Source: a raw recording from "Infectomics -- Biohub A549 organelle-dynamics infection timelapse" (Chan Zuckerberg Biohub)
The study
Live A549 human lung adenocarcinoma cells carrying fluorescent reporters are filmed in 3D on Mantis, a combined label-free and light-sheet microscope, in three conditions: uninfected (no virus or vehicle), dengue virus at MOI 5, and Zika virus at MOI 5. With this marker, 81 fields were filmed per condition, one well each.

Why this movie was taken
It is one field of the dengue well in a systematic collection. It was not chosen for what it shows and may be uneventful. Left: fluorescence, green = CAAX-mScarlet (plasma membrane), magenta = H2B-IFP (nucleus). Right: label-free phase of the same field, one plane. There are 11 frames, 120 min apart, from 5 h to 25 h after infection (taking the archive's 'hours post perturbation' as the first frame); 0.260 µm per pixel. Fluorescence is a projection that may not span the whole cell depth, reduced in size, with gamma 0.7 and fixed contrast; the brightest parts can saturate. Bleaching, drift and focus are uncorrected. No channel reports which cells are infected. Fields of one well can overlap, so they are not independent replicates.

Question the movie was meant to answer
What, if anything, changes in the cells' membranes, nuclei, shape, number and position over this period in a dengue-infected well, and does it differ from the uninfected and Zika wells?

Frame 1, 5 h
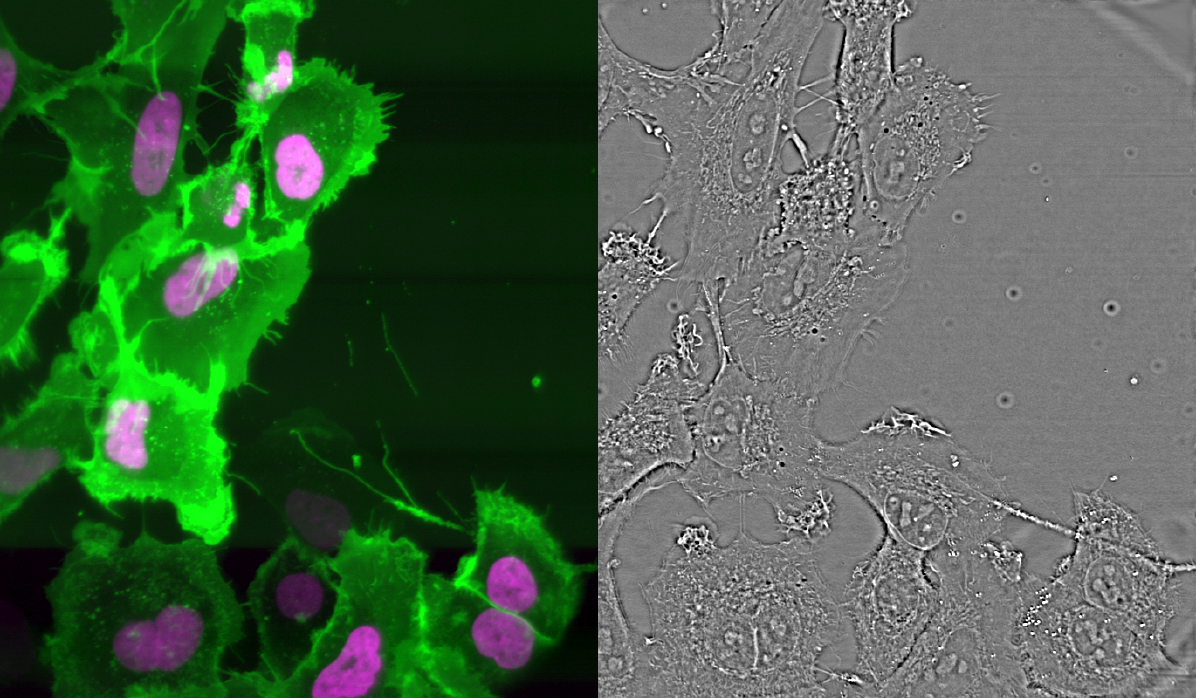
These are A549 lung epithelial cells at the edge of a loose island, with bare substrate beside them. The CAAX lipid tail anchors mScarlet to the inner face of the plasma membrane, so it outlines protrusions, folds and contacts, while H2B-IFP marks chromatin. Such cells normally spread, crawl by actin-driven protrusion and divide. Dengue enters by endocytosis and replicates on ER membranes, neither of which is labelled here, so the experiment asks whether infection alters shape, adhesion, division or survival.

At 5 h most cells are well spread and look viable: nuclei are smooth and oval, phase shows clear nucleoli, and free edges carry ruffles and spikes. Membrane-labelled threads on the bare substrate are probably retraction fibres left by cells that moved. Two neighbouring nuclei separated by a membrane seam may be sisters from a recent division. Reporter expression varies: one cell is almost dark in fluorescence yet broadly spread in phase.

Two narrow cells in the upper island have small, bright chromatin, and the lower one is rough and granular in phase. They could be dividing, compacted or dying. Published dengue cycles usually release progeny only after about half a day or more, so nothing here can yet be credited to the virus.

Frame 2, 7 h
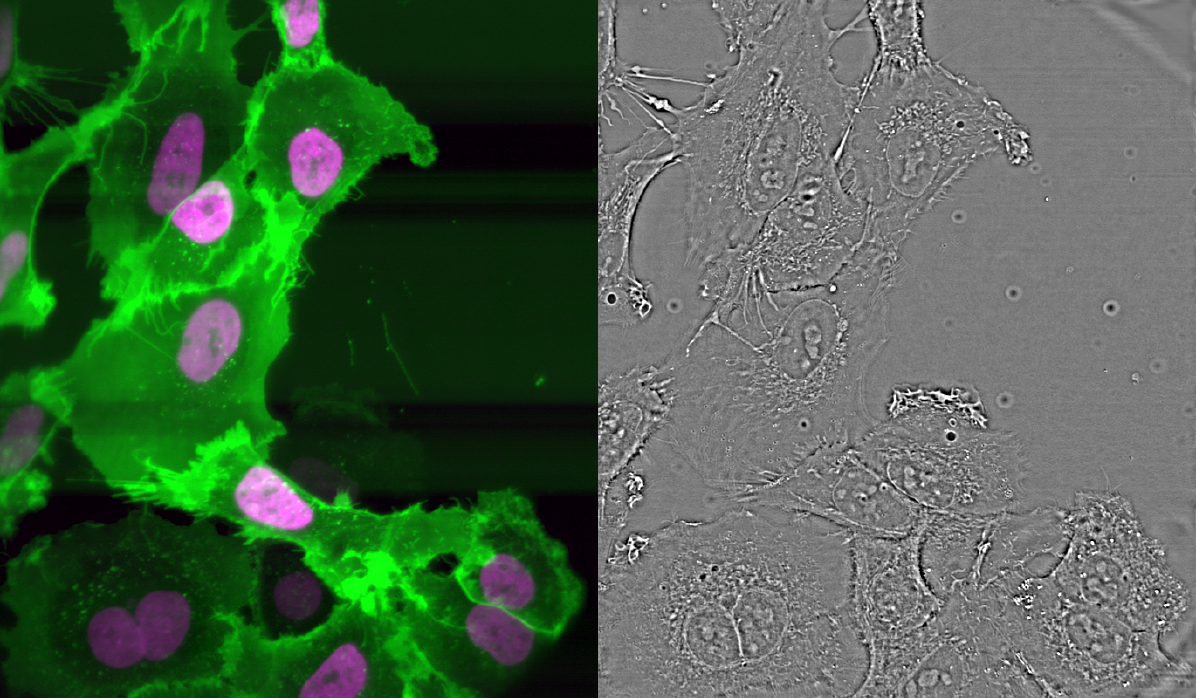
The two compact cells in the upper island were most likely sisters finishing mitosis, which settles the earlier doubt against death. Their small, bright chromatin has been replaced by larger, smooth interphase nuclei as H2B-marked chromatin decondensed. The lower sister has lost its rough, granular phase texture, flattened and formed broad contacts with its neighbours, as cells normally do when they rebuild adhesions after division.

The island is also rearranging by crawling. The strongly labelled cell from its lower part seems to have moved about two nuclear lengths, squeezing between the large cell below and the dim cell. It is now elongated, and spikes behind it are probably retraction fibres. The cell above has spread into the vacated ground, probably by lamellipodial extension once contact was released.

The large lower cell has two nuclei and no CAAX seam between them, so it is probably binucleate. No death or detachment is visible. Division, spreading and migration continue at 7 h, with no recognisable effect of dengue.

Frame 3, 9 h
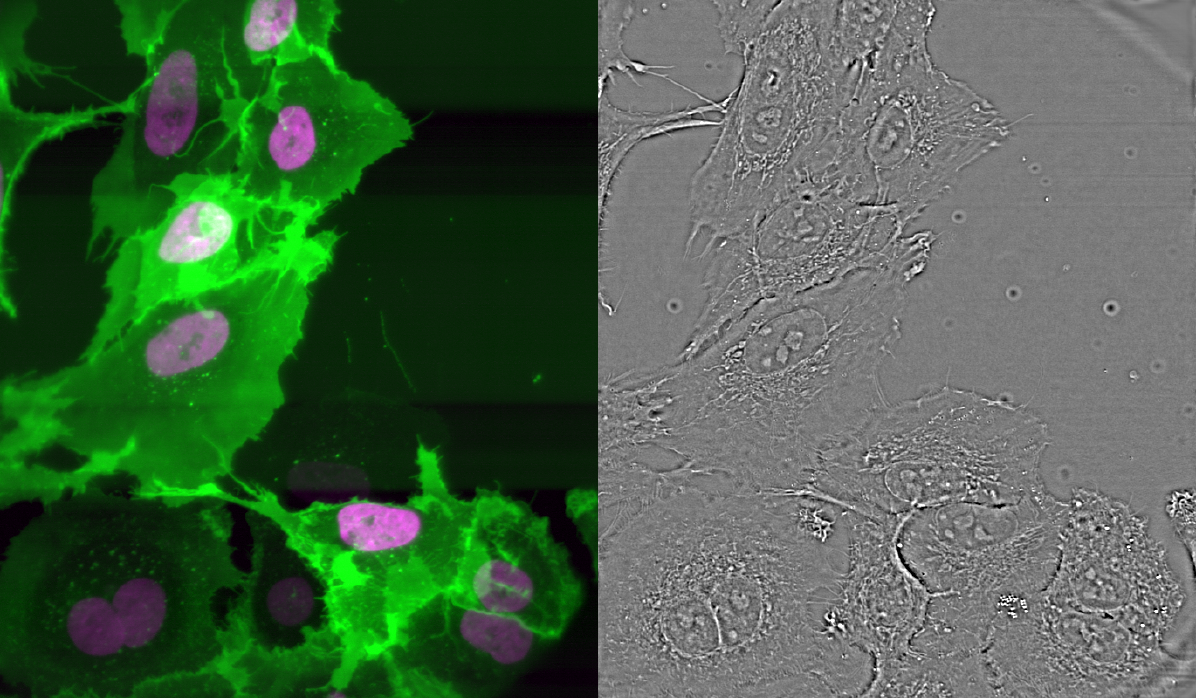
The strongly labelled cell keeps crawling the same way. Its nucleus has advanced about 28 µm, more than its own length, and its front now overlaps the pair of cells at the island's lower corner. The frayed rear seen at 7 h has drawn into a long CAAX-rich tail, supporting retraction fibres: the front advances while rear adhesions release late, probably under actomyosin pull.

The dim cell beside it has converted its thick, ruffled free edge into a broad, thin lamella in phase, as expected when protrusions attach to substrate instead of folding back. The large cell above extends toward its neighbour on the other side, and its nucleus has turned along that axis, so the cell is probably repolarising. Beside the lower pair, the ruffled edge of another cell has entered the field from outside.

The lower of the upper-island sisters now shows intense CAAX over and beside its nucleus. This could be overlying membrane folds or a juxtanuclear endosomal or Golgi pool; the projection cannot separate them. Its nucleus remains smooth, so this is not evidence of infection damage. No visible cell is dividing or dying.

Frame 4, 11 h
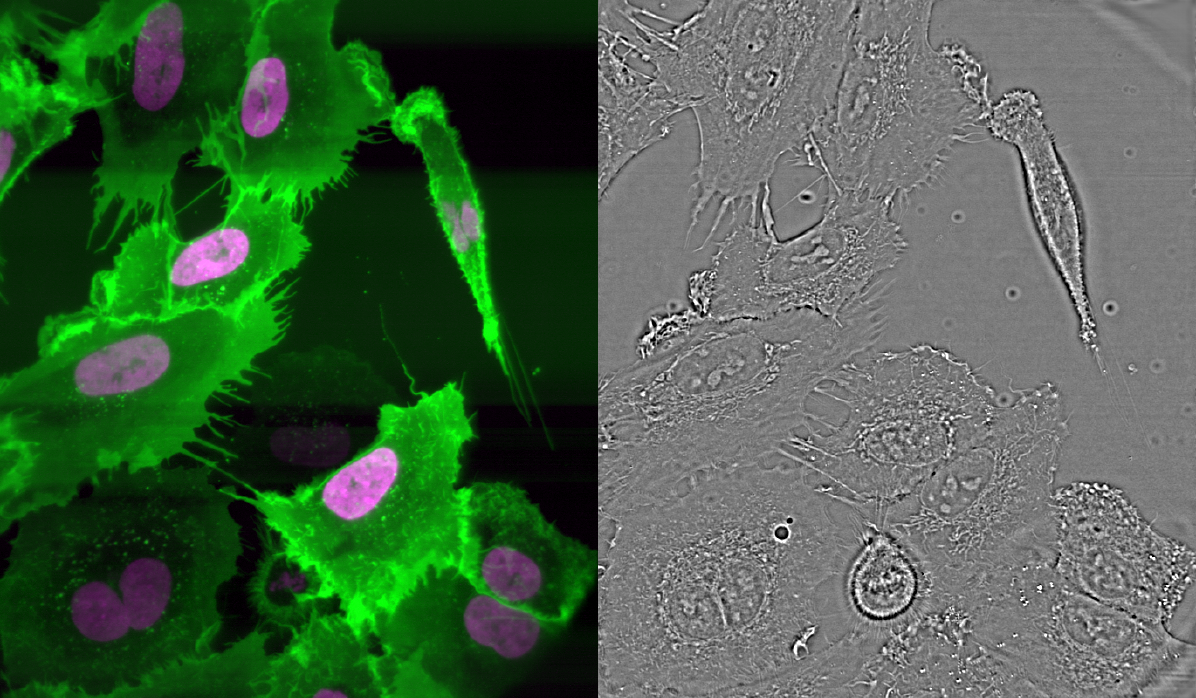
A spindle-shaped cell has crawled in across bare substrate that was empty at 9 h. Its ruffled end touches the upper island and CAAX-marked fibres trail from its opposite tip, so it probably arrived from beyond the lower island. Its nucleus looks folded, perhaps squeezed by the narrow body.

The island is loosening: the two upper cells have pulled away from the lower sister, opening a gap bridged by a thin strand. The large cell below has moved its nucleus away from its free edge, which now trails retraction fibres, supporting the repolarisation suspected earlier. The strongly labelled cell has turned back, extending a broad protrusion onto free substrate.

The sister's intense CAAX over the nucleus has gone, favouring transient membrane folds over a lasting Golgi pool.

Beside the binucleate cell, a weakly labelled, previously spread cell has rounded up with small, irregular chromatin. This could be mitotic entry or early death; later chromatin should decide. No change is specific to dengue.

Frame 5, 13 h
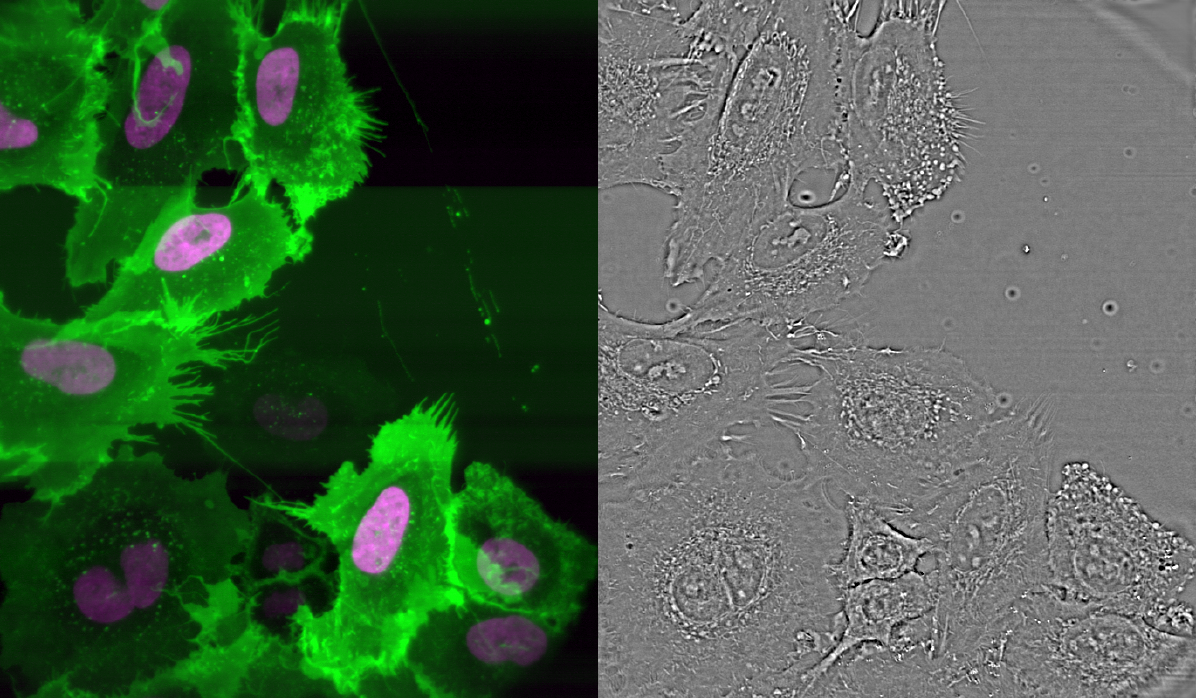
The rounded cell beside the binucleate cell was in mitosis, not dying. Two small daughters now sit in its place, each with its own weakly H2B-labelled nucleus. They are already angular and attached in phase, so they are re-forming adhesions. Division therefore still completes at 13 h, although whether this cell is infected is unknown.

The dim, spread cell's oval nucleus has bent into a bean, with small CAAX puncta gathered in and around the hollow. A cluster of organelles beside the nucleus is probably pressing on it; phase is granular around the nucleus, but nothing here identifies the organelles.

The spindle-shaped cell has crawled out past the upper island, leaving broken, beaded CAAX threads along its path. These are probably retraction fibres torn from the departing rear, and they support the same origin for the threads seen at 5 h.

The loosening at 11 h has partly reversed, as membrane from the upper cells and the sister now narrows the gap. The right-hand upper cell has drawn in its broad lamella, and its free side is spiky, folded and granular in phase. Ruffling, uptake vesicles or early stress could each explain this. The large cell's nucleus keeps moving away from its edge as the trailing fibres lengthen. No cell is visibly dying.

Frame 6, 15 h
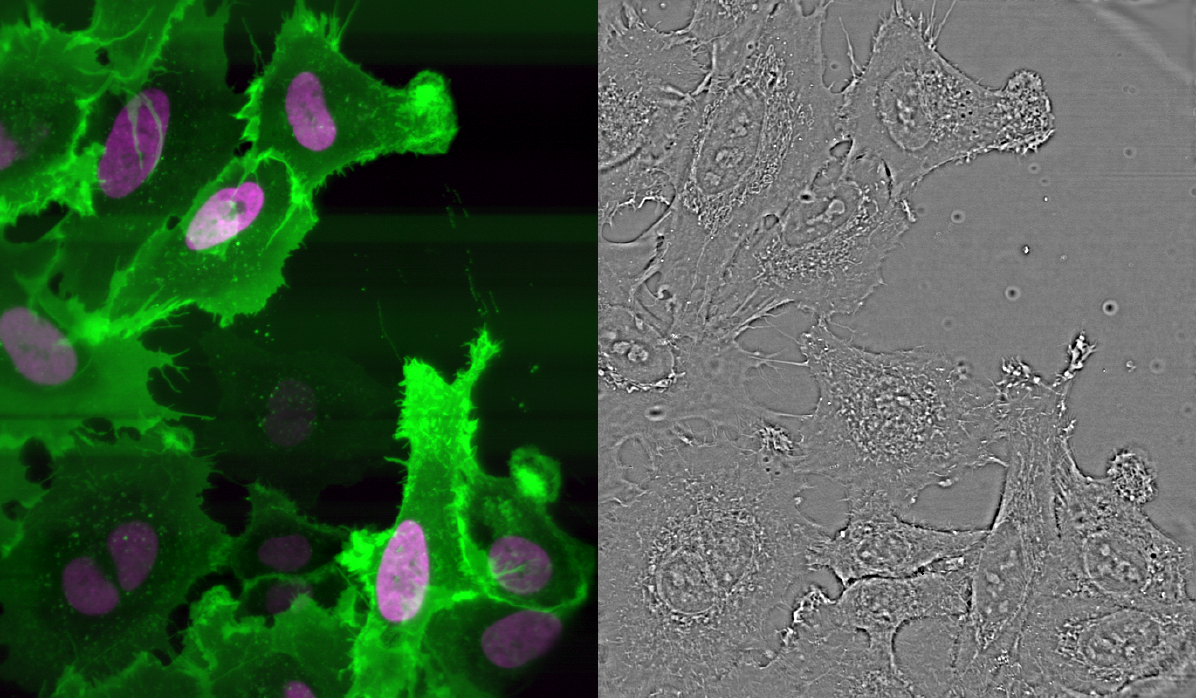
The free-edge cells are reshaping by localised ruffling and extension, and none is visibly dying. The right-hand upper cell has stretched over bare substrate as a tapered arm ending in a CAAX-rich, folded knob. Its phase granularity now sits mainly there and its body looks smoother, favouring ruffling, perhaps with fluid uptake, over the stress raised at 13 h. A similar knob tops the rightmost lower cell.

The strongly labelled cell has elongated into two arms while its nucleus shifted the opposite way, so the cell is stretching rather than advancing. The arms reach the old membrane threads, possibly by contact guidance along them.

The large left-hand cell's nucleus moved further inward and its trailing edge pulled back, leaving short fibres, as expected when rear adhesions finally release.

The gap beside the sister has closed. CAAX again overlies part of its nucleus, which is now notched, probably by overlying folds or crowding. The mitotic daughters are spreading, the upper reaching the strongly labelled cell. None of this is specific to dengue.

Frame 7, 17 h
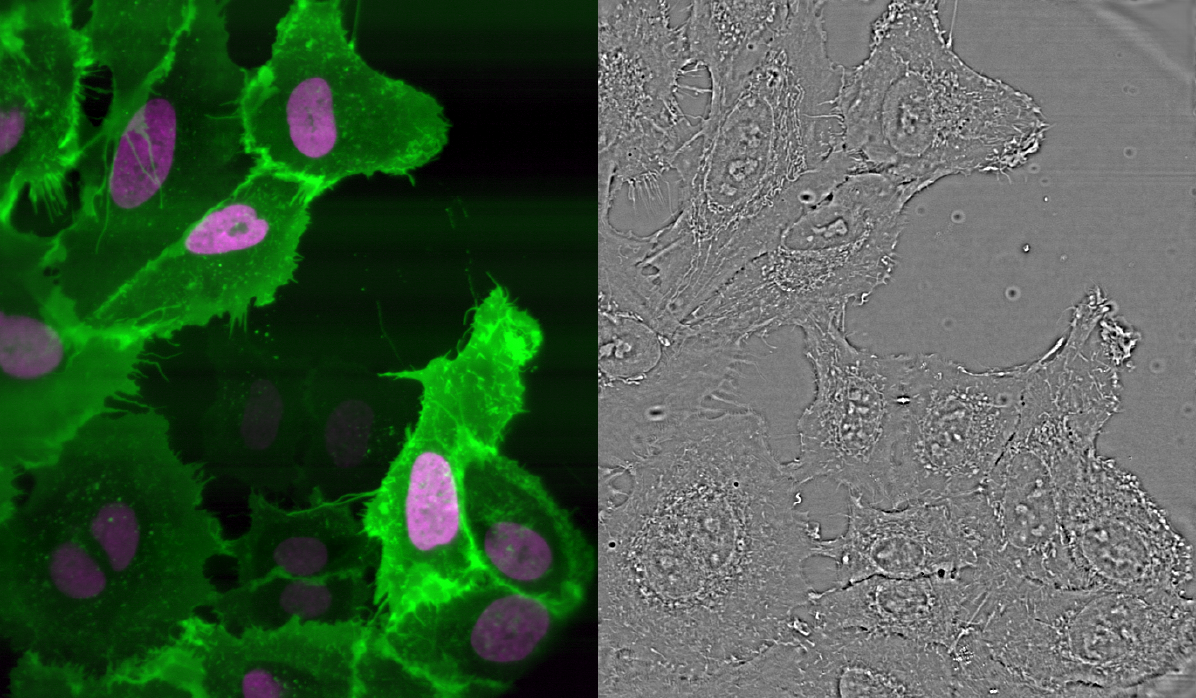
The dim, broadly spread cell has divided. Its single weakly H2B-labelled nucleus has been replaced by two similarly faint, smooth nuclei, each in its own flattened cell in phase. A small refractile spot on their border could be a midbody, the remnant of the cytokinetic bridge. An arriving dim neighbour is less likely, because the pair occupies the parent's place. Rounding, division and respreading all fell between frames, so this cell could still complete mitosis and rebuild its adhesions quickly, infected or not.

The strongly labelled cell is now advancing rather than only stretching. Its two arms have given way to one broad protrusion with a folded tip, a thin spike remains on the side of the lost arm, and its nucleus has moved most of a nuclear length forward.

The right-hand upper cell's knob has flattened into a lamella, and the rightmost lower cell's has gone, supporting transient ruffling. CAAX has cleared from the sister's nucleus, whose remaining H2B-poor hole probably marks a nucleolus. No visible cell is dying.

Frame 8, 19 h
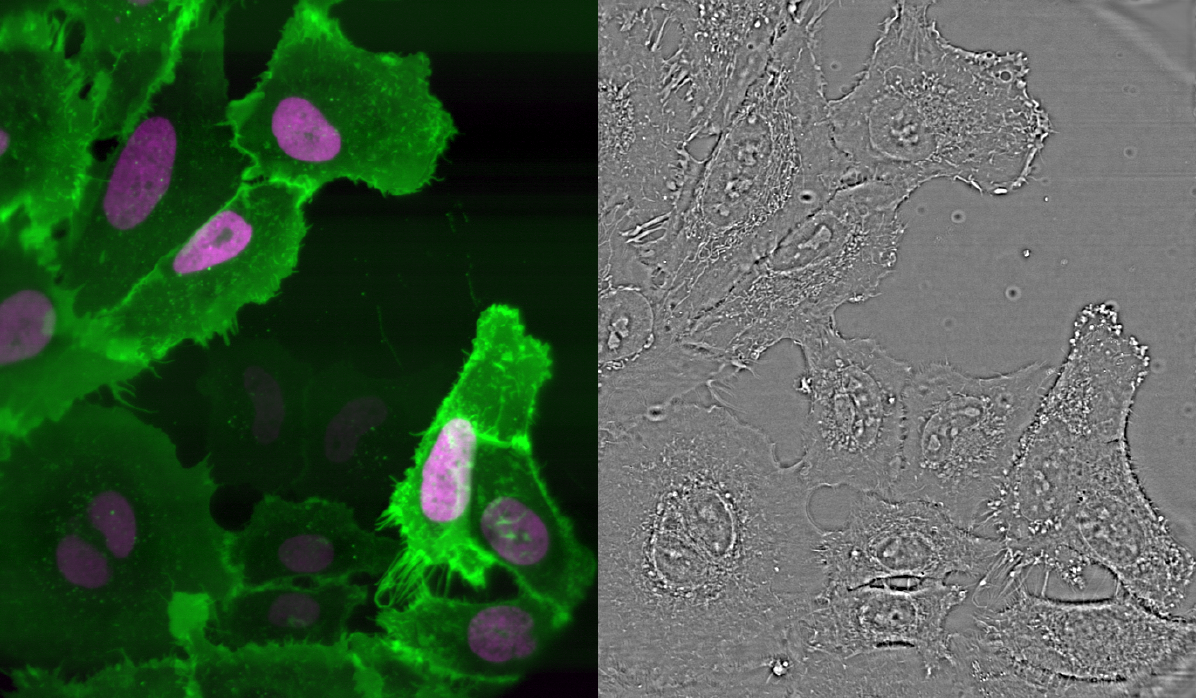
The strongly labelled cell is now releasing its rear rather than extending its front. Its rear has peeled off the neighbours below, leaving a fan of looped, CAAX-rich retraction fibres, and its nucleus has moved forward by about 9 µm, a third of its length. The leading tip has not advanced, but its thick fold has flattened. Actomyosin contraction is the probable driver. A gap has opened where this cell and its right-hand neighbour met the lower cell, which remains well spread, so this is local loss of contact rather than detachment.

Both daughters of the dim cell stay flat, but their oval nuclei have become bean-shaped, with CAAX puncta on the concave sides. Their mother's nucleus was bent in the same way at 13 h, before it divided, so the shape recurs in this lineage. Organelles clustered around the centrosome may be indenting them. Zika replication compartments can bend nuclei into beans (PMC8699624), but uninfected A549 nuclei in this experiment are also notched, so infection cannot be inferred.

The earlier mitotic daughters have partly separated along their shared border. The right-hand upper cell has broadened its lamella. No visible cell is dying.

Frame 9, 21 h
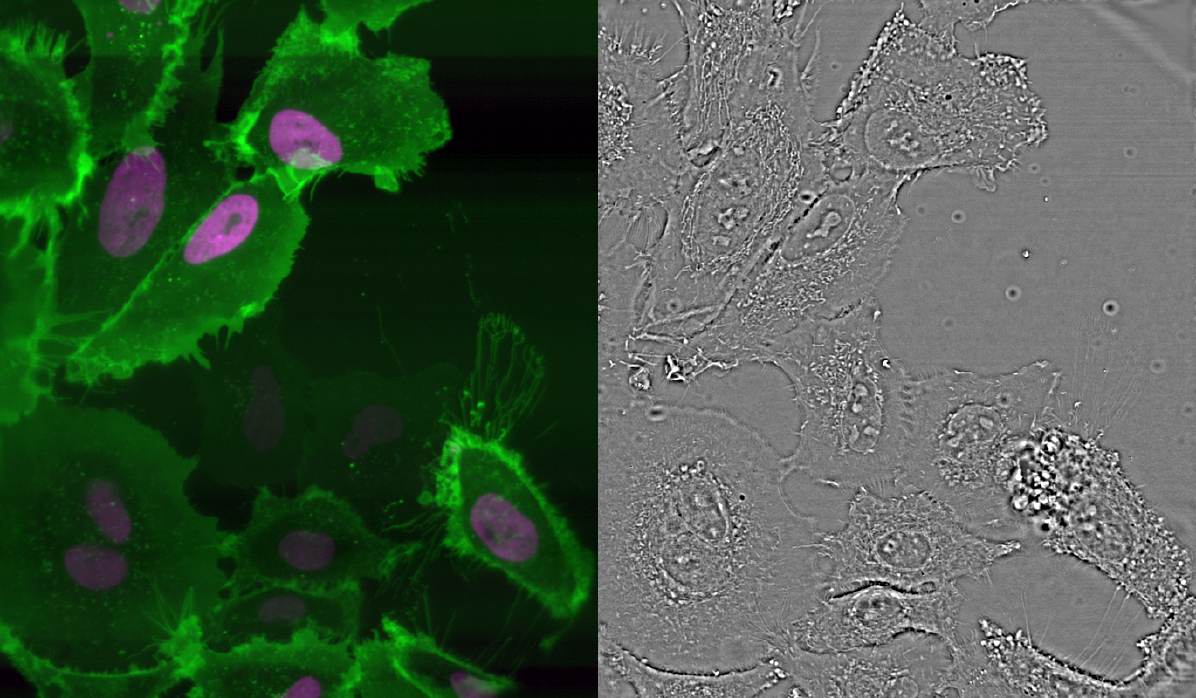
The strongly labelled cell has collapsed inward, in what is probably the first death seen here. CAAX-rich retraction fibres still mark its former tip and side, converging on a compact body against its neighbour. In phase that body is a cluster of round, refractile bodies, and CAAX there forms small rings, which fits apoptotic contraction and blebbing. Its large H2B nucleus is gone from the projection, leaving only a small patch among the rings, so the chromatin has fragmented or risen above the projected depth. Rounding for mitosis also leaves such fibres and cannot be fully excluded, although the cluster lacks the smooth outline of the mitotic cell seen at 11 h. Dengue could kill the cell at 21 h, but isolated deaths also occur without infection. The rear release noted at 19 h may have been the start of this collapse, rather than ordinary crawling.

The right-hand neighbour keeps an intact nucleus, while the lower cell has drawn away, widening their gap. Of the dim daughters' nuclei, one has straightened and the other is more deeply notched, suggesting changing local forces rather than a shared progressive injury.

